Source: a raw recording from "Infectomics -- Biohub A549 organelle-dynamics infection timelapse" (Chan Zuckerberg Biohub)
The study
The archive films live A549 human lung adenocarcinoma cells carrying a fluorescent organelle reporter, in 3D over time on Mantis, a combined label-free and light-sheet microscope, with no virus, Zika virus or Dengue virus.

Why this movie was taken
It is one of many fields collected to follow organelles during infection, not chosen for what it shows; 6 fields with this marker are Zika, 12 Dengue and 12 uninfected. Here well B2 received Zika virus at MOI 5. Top: fluorescence, green = G3BP1, a cytosolic protein that gathers in stress granules. A viral sensor (magenta) is listed, but this well shows only background there, so no channel reports which cells are infected. Bottom: label-free phase of the same field, one plane. 22 frames, 27.8 min apart, from 5 to 14.73 h after infection (taking the archive's time as that of the first frame); 0.190 µm per pixel. Fluorescence is a projection that may miss part of the cells' depth, shown with gamma 0.7 and fixed contrast; the brightest parts can saturate. Bleaching, drift and focus are uncorrected. Fields of one well may overlap.

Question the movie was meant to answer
How do G3BP1 distribution and the cells' shape and behaviour compare over these hours between Zika-exposed and uninfected cells, if they differ at all?

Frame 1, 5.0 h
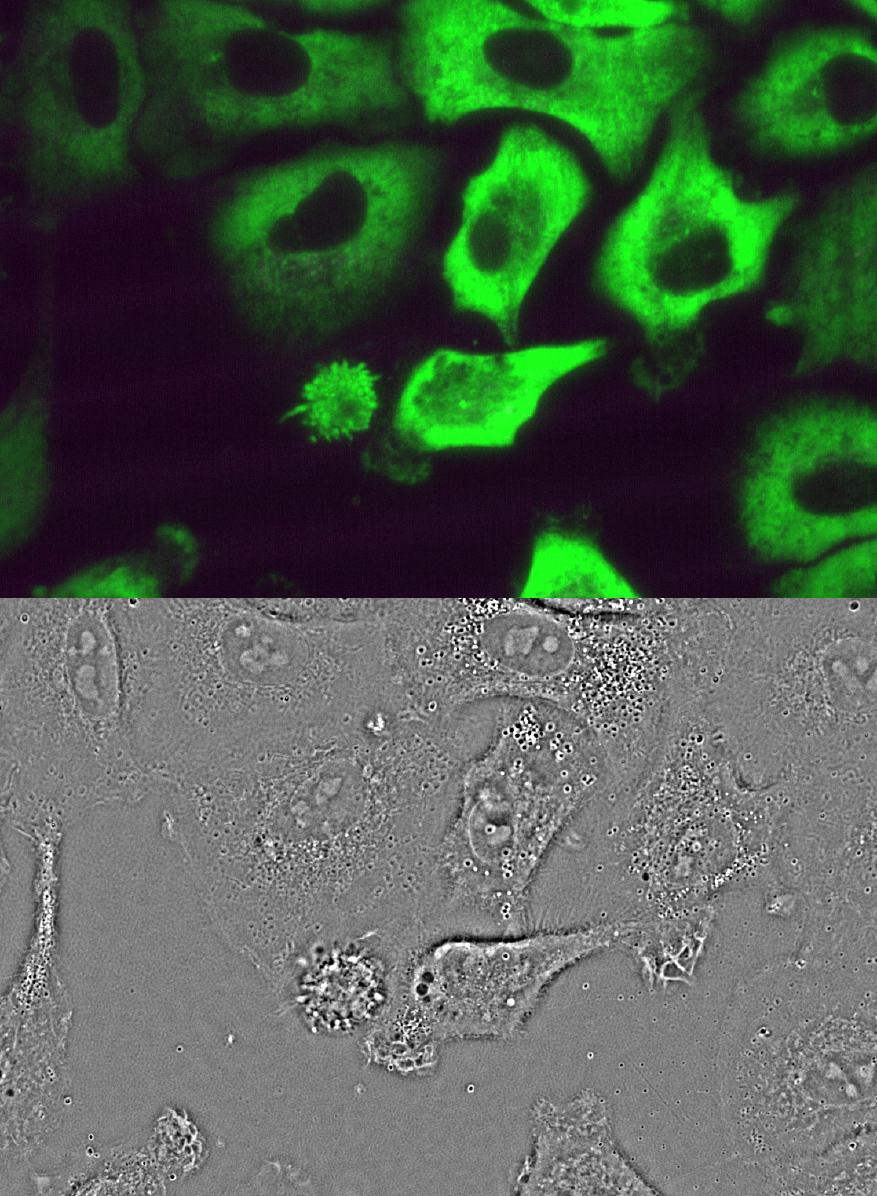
These A549 lung epithelial cells carry G3BP1, an RNA-binding protein that normally stays dispersed in the cytosol. When stress halts translation, typically through eIF2α phosphorylation, stalled mRNAs are released and G3BP1 condenses with them into stress granules. Zika replicates its RNA on remodelled ER membranes, and double-stranded RNA can activate the kinase PKR. In other work, however, flaviviruses often blunt granule assembly, and overexpressed Zika capsid protein binds G3BP1 (PMC6613768). The movie therefore tests whether exposed cells form granules, stay diffuse or change shape; without a working sensor, no single cell can be called infected.

At 5 h, G3BP1 is still mostly diffuse: it fills the cytoplasm, is largely excluded from nuclei, and thins where organelles and vesicles crowd around them. One compact cell holds a single small bright spot near its centre, and the upper-right cell holds another beside its nucleus. One spot per cell in that place is too little to call a stress response. Brightness differs widely between cells, probably through reporter expression and cell thickness.

Most cells are spread, with clear nucleoli, and several extend ruffled, G3BP1-poor lamellae into open space, so they look adherent and motile. The compact cell already holds a pair of fluid-looking vacuoles, each about 2 µm wide, at its left end. Near that end, a small round body covered in projections could be a detaching or dying cell, or one rounded for another reason; one frame cannot decide, nor tie it to Zika.

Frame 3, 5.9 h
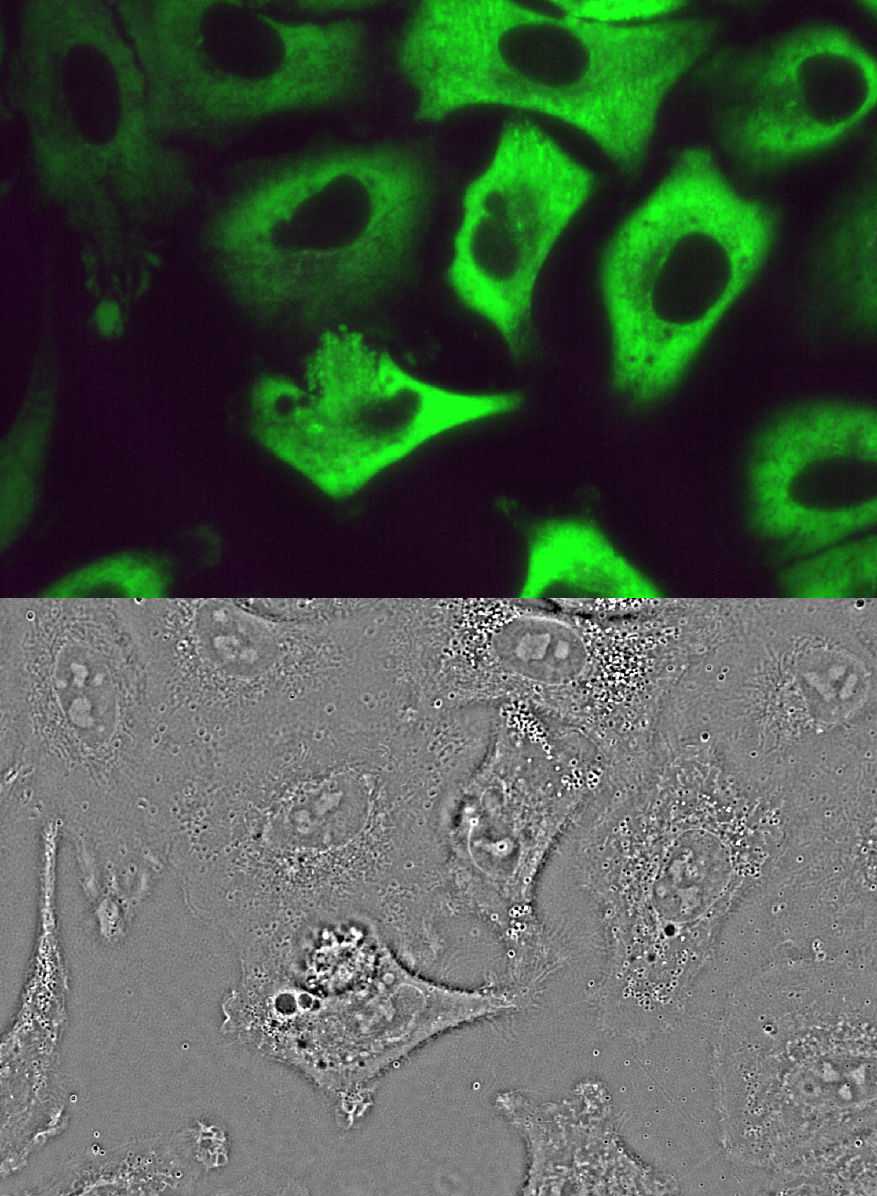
The most active cells are migrating and probably drinking in medium, while G3BP1 stays largely diffuse. The compact cell advances on the side where its ruffled lamella lay, reaches the round body by 5.5 h and partly underlies or overlaps it by 5.9 h. The round body keeps its projections and its G3BP1, so it has not burst, but contact alone does not show engulfment or fusion.

The compact cell's vacuoles, which exclude G3BP1, were there before it touched the body, so contact did not start them. They enlarge as it advances: the biggest is about 2.7 µm wide at 5.5 h and 3.5 µm at 5.9 h. They may be macropinosomes, made when ruffles fold back and enclose fluid; swollen endosomes would look similar. The neighbour to the right also elongates toward its former ruffle and gains smaller vacuoles, and the dim cell at upper left pushes a ruffled protrusion into open space.

The few small G3BP1 spots, in the compact cell and beside one neighbour's nucleus, are those already present at 5 h and are too sparse to indicate a stress-granule response. None of this can yet be assigned to Zika.

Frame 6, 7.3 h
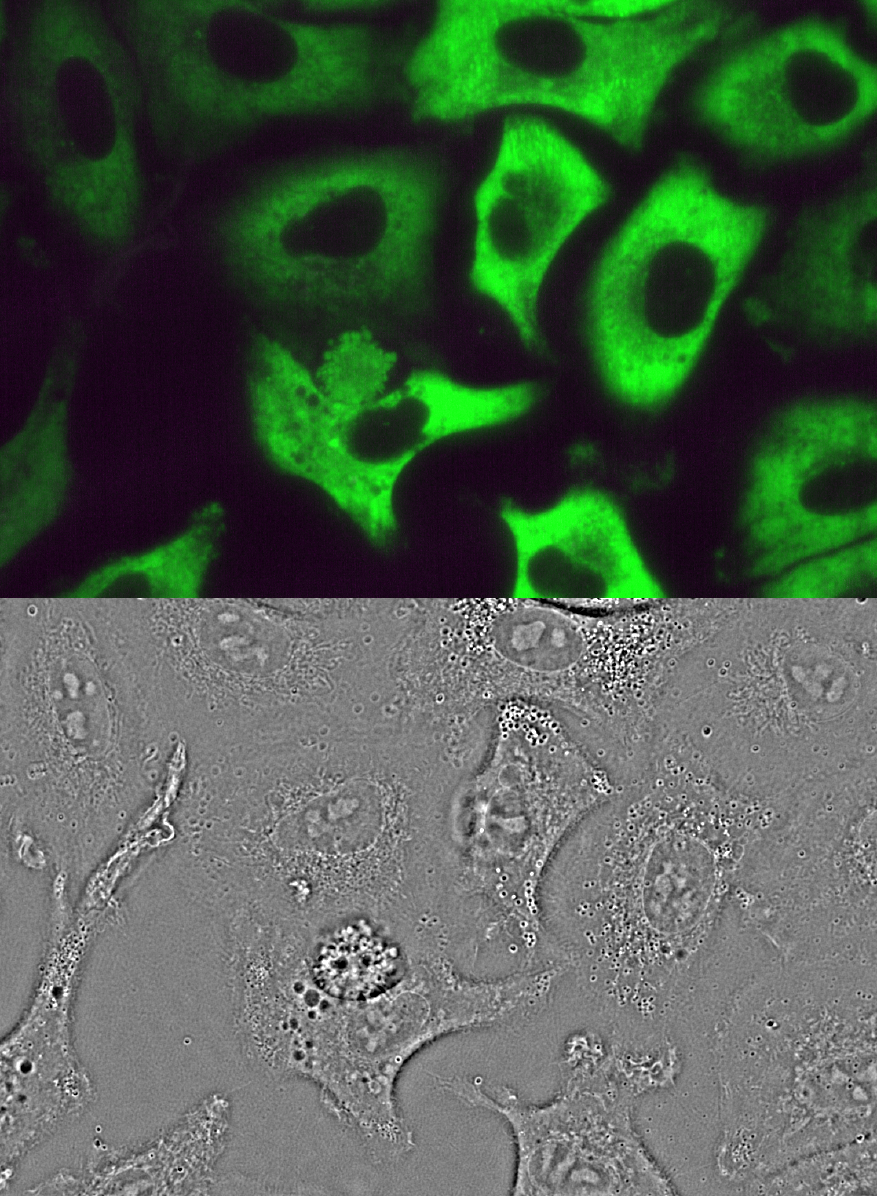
The most motile cells keep switching where they push, while G3BP1 stays dispersed. The compact cell extends a ruffle-tipped arm downward at 6.4 h and ruffles along its left edge by 6.9 h; by 7.3 h it has spread into a three-armed shape. The cell below it ruffles toward the left at 6.9 h, then along its top and right by 7.3 h. Local bursts of actin assembly probably drive these shifts.

Between 5.9 and 6.4 h the thin margin of the dim upper-left cell becomes a folded, G3BP1-poor strip about 35 µm long, which is still there at 7.3 h. A ruffle or retracting lamella folding over would both give this shape.

In the compact cell, the largest vacuoles give way to several smaller ones near the round body. Macropinosomes mature by losing fluid and dividing, so this fits, although swollen endosomes could also shrink. The round body sits in an indentation of the cell with a distinct border and keeps its blebs and dimmer G3BP1. This argues against completed fusion and rupture; engulfment is still unresolved.

The small G3BP1 spot beside the compact cell's nucleus is still there, but no cell shows a stress-granule response. None of this behaviour identifies infected cells.

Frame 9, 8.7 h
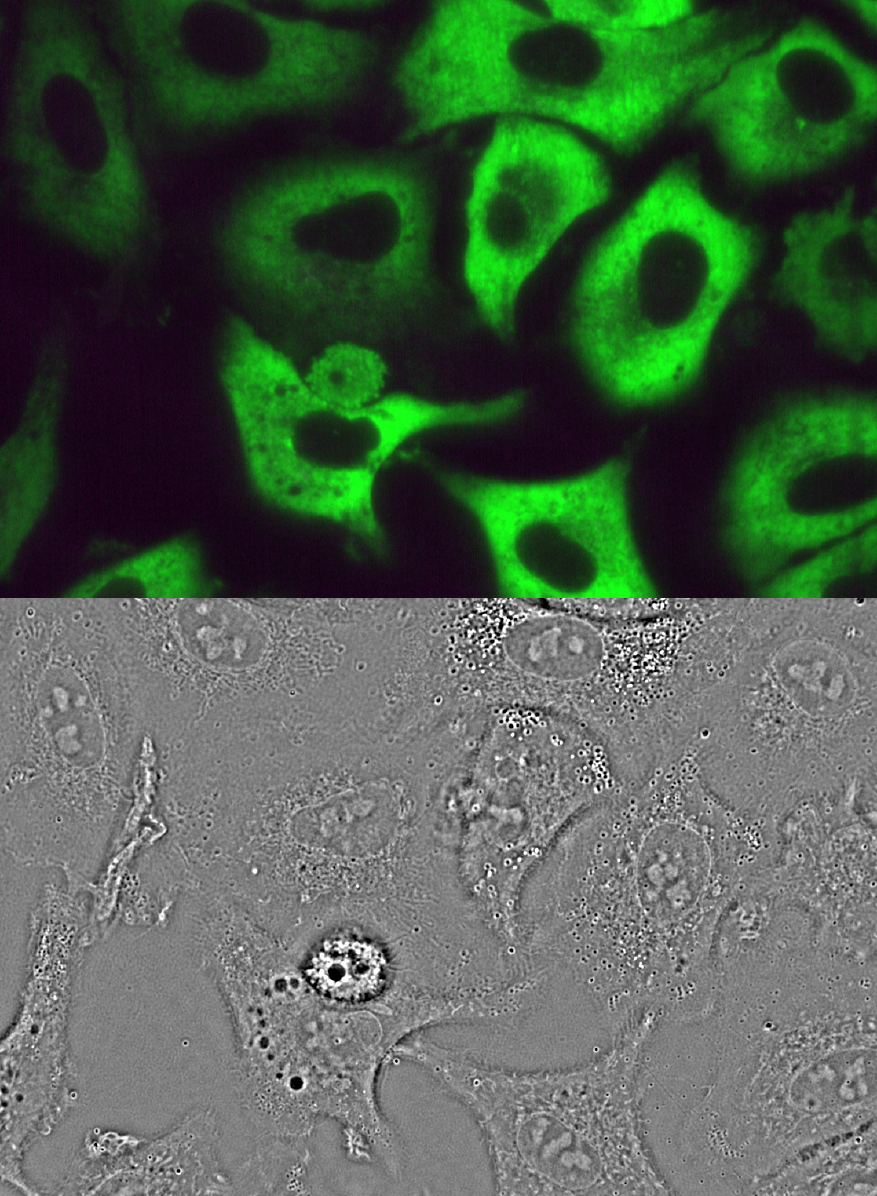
A cell at the right edge of the field rounds up and respreads within about an hour. Flat at 7.8 h, it is a dense ball anchored by radiating retraction fibres at 8.2 h and flat again with a jagged margin at 8.7 h. Its nucleus at 8.7 h is not yet sharply free of G3BP1, as expected if the nuclear envelope had just re-formed, so this may be mitotic rounding and exit. Yet three cells seen dividing in uninfected fields stayed rounded for two or three successive frames and left clear pairs. Here only one frame is rounded, and no chromosomes or daughter pair are visible, so a brief contraction remains possible.

The cell below the compact cell replaces its ruffles with pointed arms, one of which touches the compact cell by 8.7 h. The compact cell shortens its lower arm and gains a large vacuole there, so vacuoles also appear away from the round body. That body now contains a clear G3BP1-poor vacuole but keeps its blebs and separate border, still without evidence of lysis or fusion.

G3BP1 stays diffuse; single spots beside two nuclei are not a stress-granule response, and uninfected cells carry similar ones.

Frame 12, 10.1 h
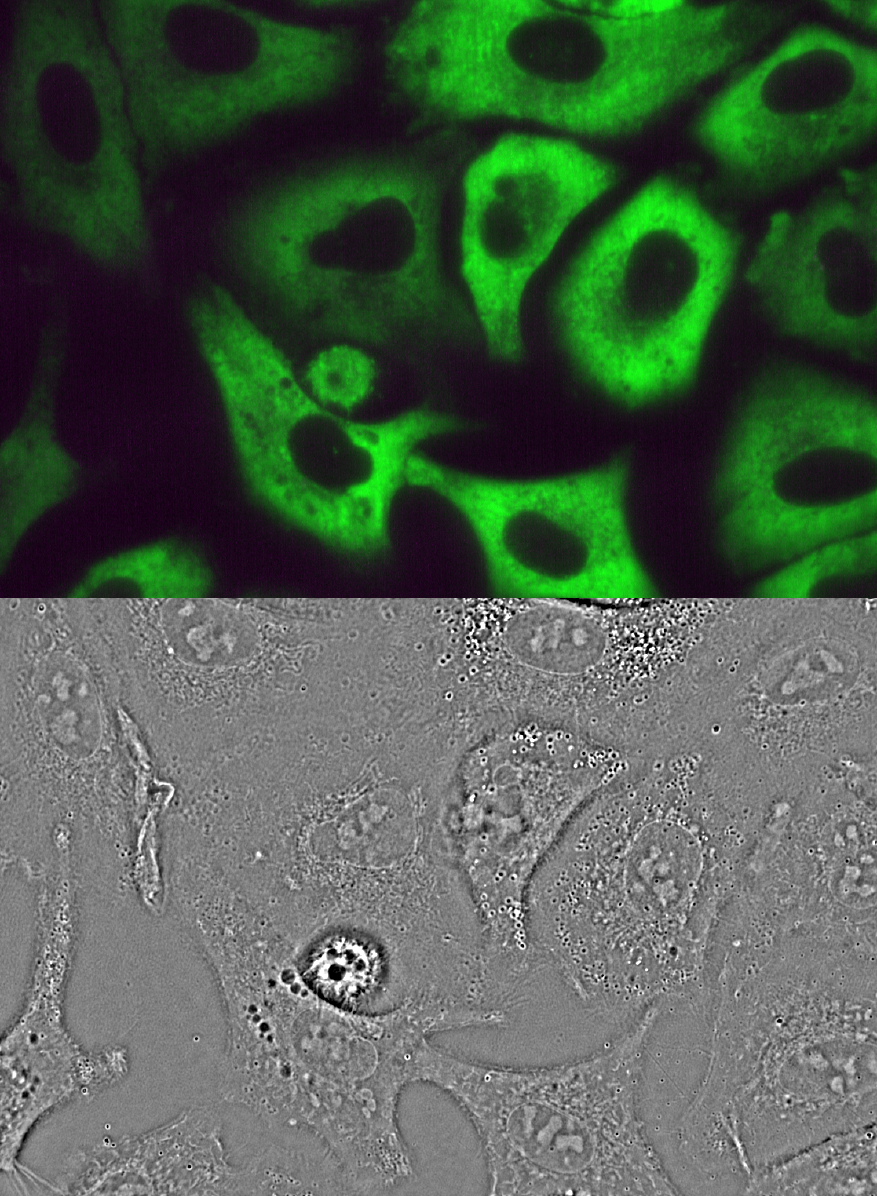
The compact cell is reshaping into a long spindle and slides along the round body rather than swallowing it. It extends its upper-left end, draws in its lower arm and thins its right arm, probably because adhesions release there while actin pushes the opposite end. The pocket that held the body flattens by 9.6 h, leaving the body beside the edge with a dark border, its G3BP1 and several internal vacuoles. This weakens engulfment, although the body's height relative to the cell is unresolved. The large vacuole in the former lower arm shrinks from about 2.3 µm at 8.7 h to 1.4 µm. Macropinosomes shrink too, but in stimulated macrophages cell volume returns to baseline within about 30 minutes (PMC9630563), so slower endosomal vacuoles are also plausible.

The neighbour below keeps its contact and broadens the touching tip by 10.1 h, while the elongated cell at the left edge starts a ruffled side branch. The respread right-edge cell has a sharply G3BP1-free nucleus and visible nucleoli from 9.2 h but still carries blunt lobes at 10.1 h; with no daughter identified, mitosis remains unproven.

G3BP1 remains dispersed. The single spot beside the upper-right cell's nucleus persists at every frame and moves with the nucleus. Uninfected cells hold similar lasting spots, so it is probably a stable perinuclear structure rather than a stress granule.

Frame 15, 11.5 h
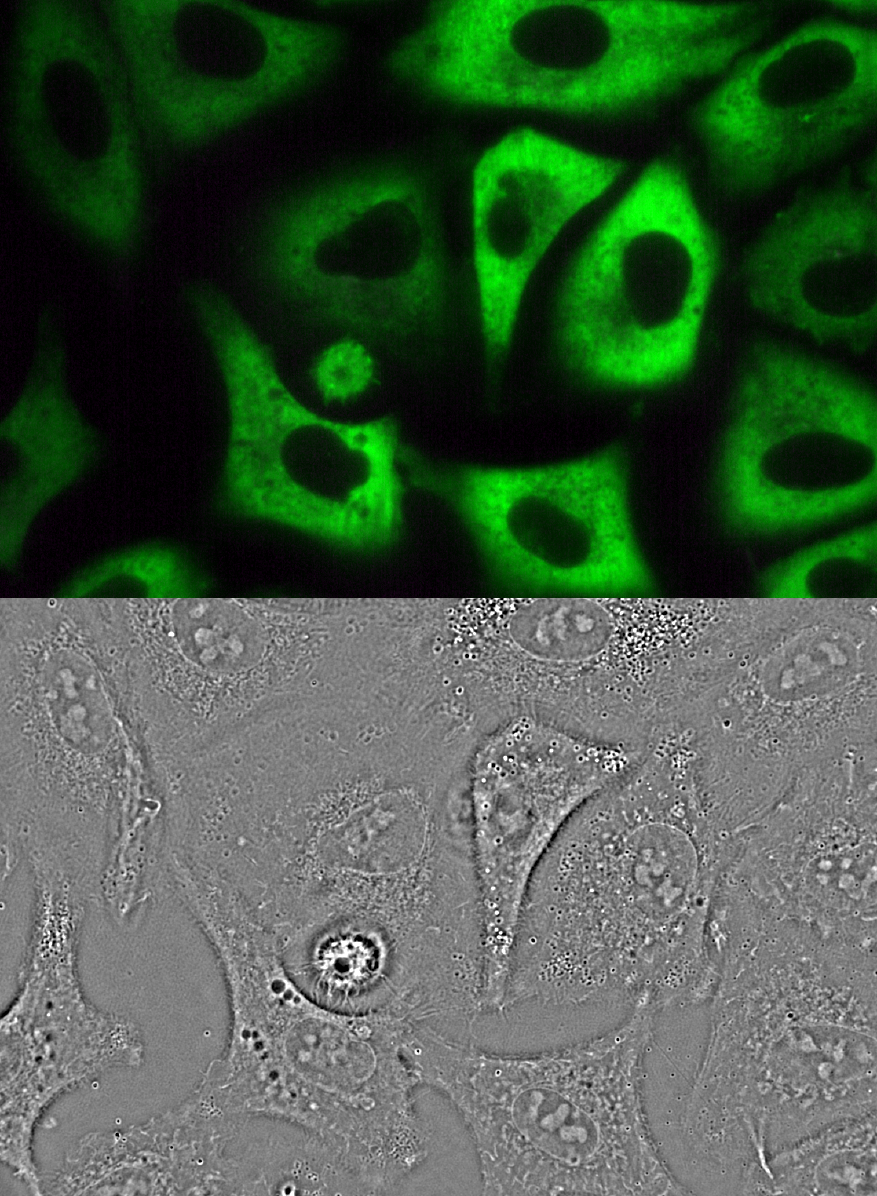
The cells keep trading protrusions for retractions, and those around the central gap partly close it, while G3BP1 stays dispersed. The compact cell withdraws its thin right arm by 11.0 h and ends bluntly there, as expected if the arm's adhesions released. The cell below keeps contact, though its tip is dimmer in G3BP1 by 11.5 h, probably because it has thinned. Above, the triangular cell stretches its blunt lower end into a narrow tail, and thin margins, nearly invisible by G3BP1, shrink the gap to a narrow lens. At the left edge, the elongated cell widens its side branch into a broad front.

The round body still lies beside the compact cell and keeps its G3BP1, but is smaller than at 8.7 h and now carries fine radiating spikes, perhaps retraction fibres or filopodia. This further weakens engulfment and lysis, without proving viability.

The single spot beside the upper-right nucleus remains, clear and unmultiplied, which is not how a stress-granule response looks. Nothing here identifies infection.

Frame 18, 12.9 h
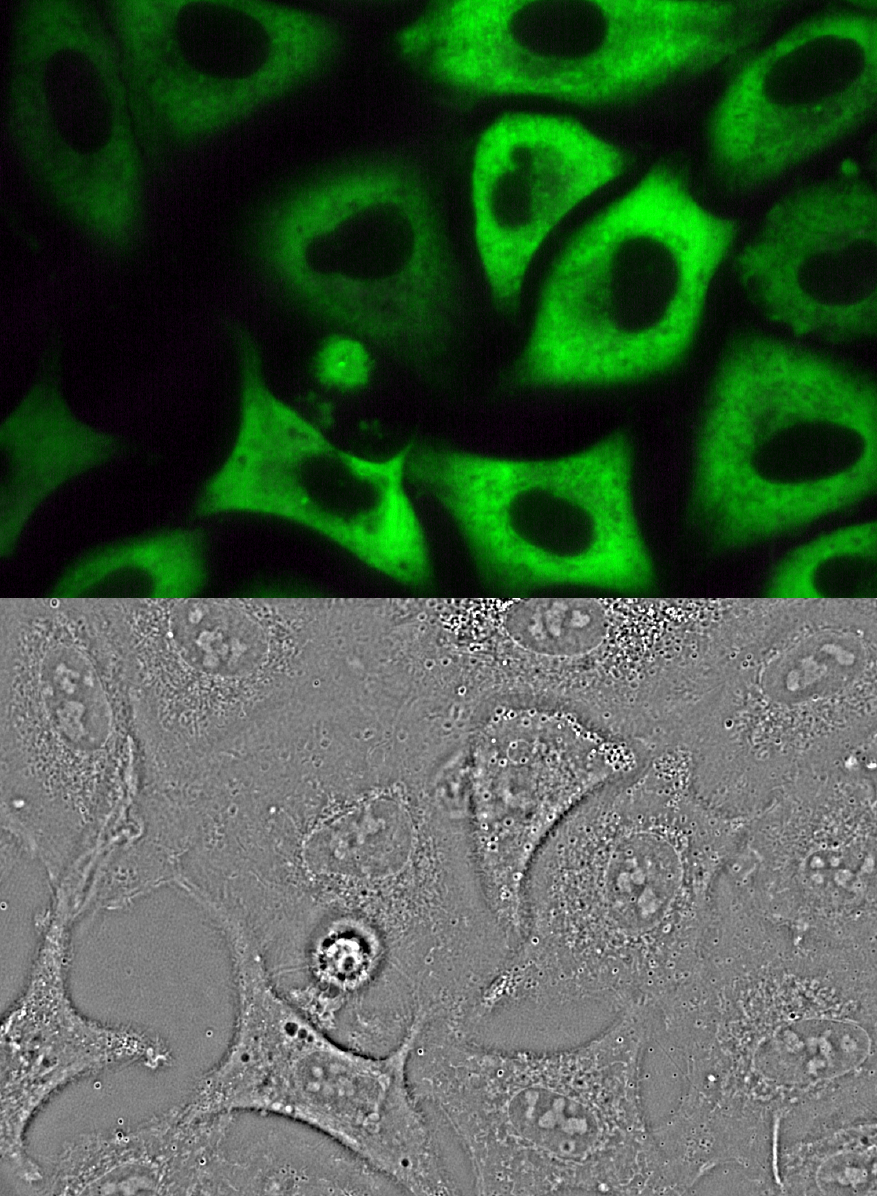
The compact cell pulls itself into a taut, concave-sided shape. Its upper and left edges already bow inward at 11.9 h, and between 12.4 and 12.9 h the lower edge flips from convex to concave while the lower-right corner stretches outward. Edges bowed between pointed corners are expected when actomyosin pulls against a few remaining adhesions, and G3BP1 brightens in its right arm, probably because the cytoplasm there has thickened.

Small G3BP1-containing patches appear between this cell and the round body by 12.9 h, matching crumpled material in phase. They could be ruffles or fragments shed by either partner. The body is more compact, its spikes shorter, and one or two bright specks stand out inside it, but it still holds G3BP1, so it has not visibly lysed.

The triangular cell withdraws its tail, while its right-hand neighbour pushes a corner toward the vacated place. The elongated left-edge cell narrows its broad front into a pointed arm, so that advance was temporary. The right-edge cell roughens its margin again and carries a small bleb-like bulge.

G3BP1 stays diffuse; one spot beside the compact cell's nucleus and one beside the upper-right cell's are not a stress-granule response.

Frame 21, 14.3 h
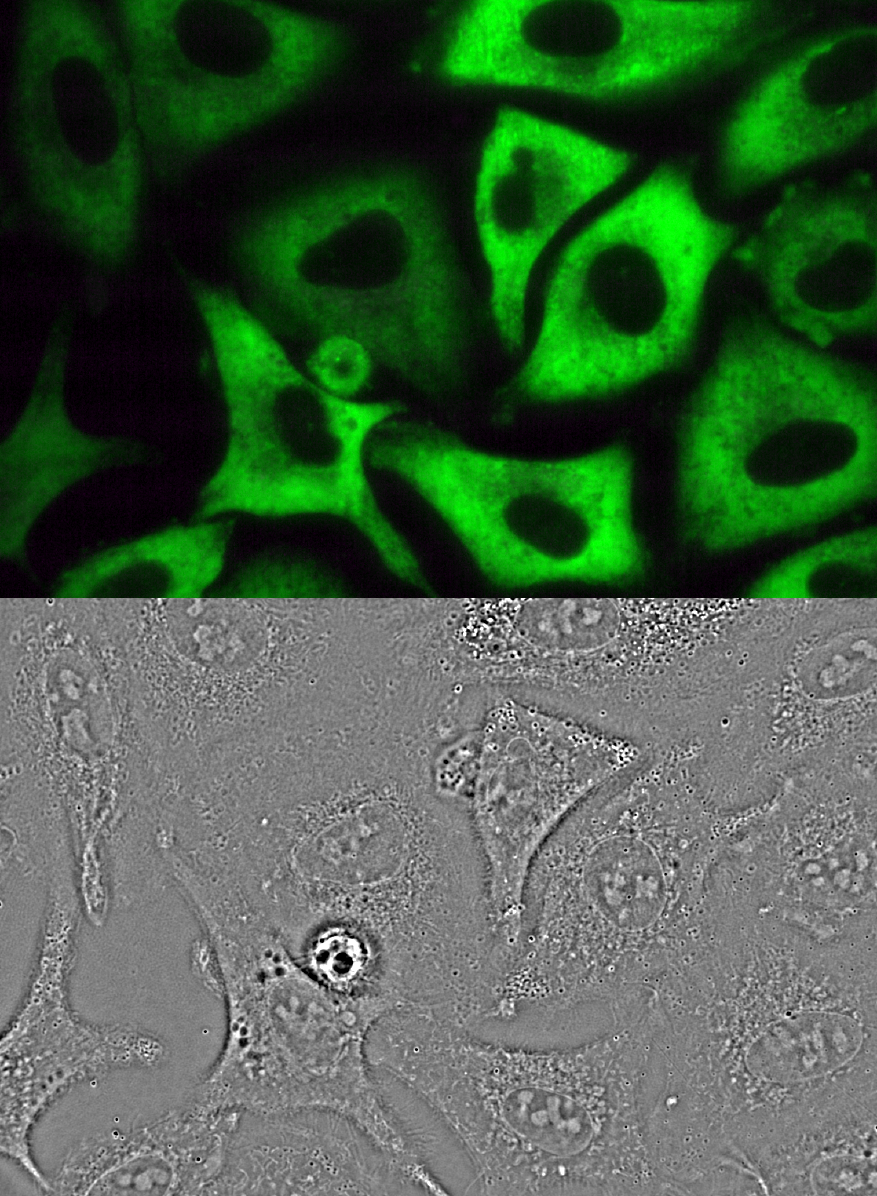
The compact cell is migrating again: it advances up and left, carrying its nucleus with it, and leaves its lower-right arm stretched into a thin tail. Actin-driven spreading at the front, with actomyosin pulling a still-attached rear, would produce this. By 14.3 h its right corner sharpens toward the neighbour below, and dark vacuoles cluster on the side nearer the front.

The advance brings the cell's edge back against the round body, which keeps a distinct border and now shows a G3BP1-poor centre within a ring, probably a vacuole. The patches between them persist in part at 13.3 h but are gone by 13.8 h; ruffles drawn back in or fragments lost could both explain this.

The triangular cell re-extends its tail, beside a vesicle-rich, G3BP1-poor mass at its left edge. The right-edge cell gains more bleb-like lobes, suggesting cortical contraction or weak membrane attachment, not necessarily death.

G3BP1 stays diffuse, and the compact cell's perinuclear spot fades after 13.3 h. There is still no stress-granule response.

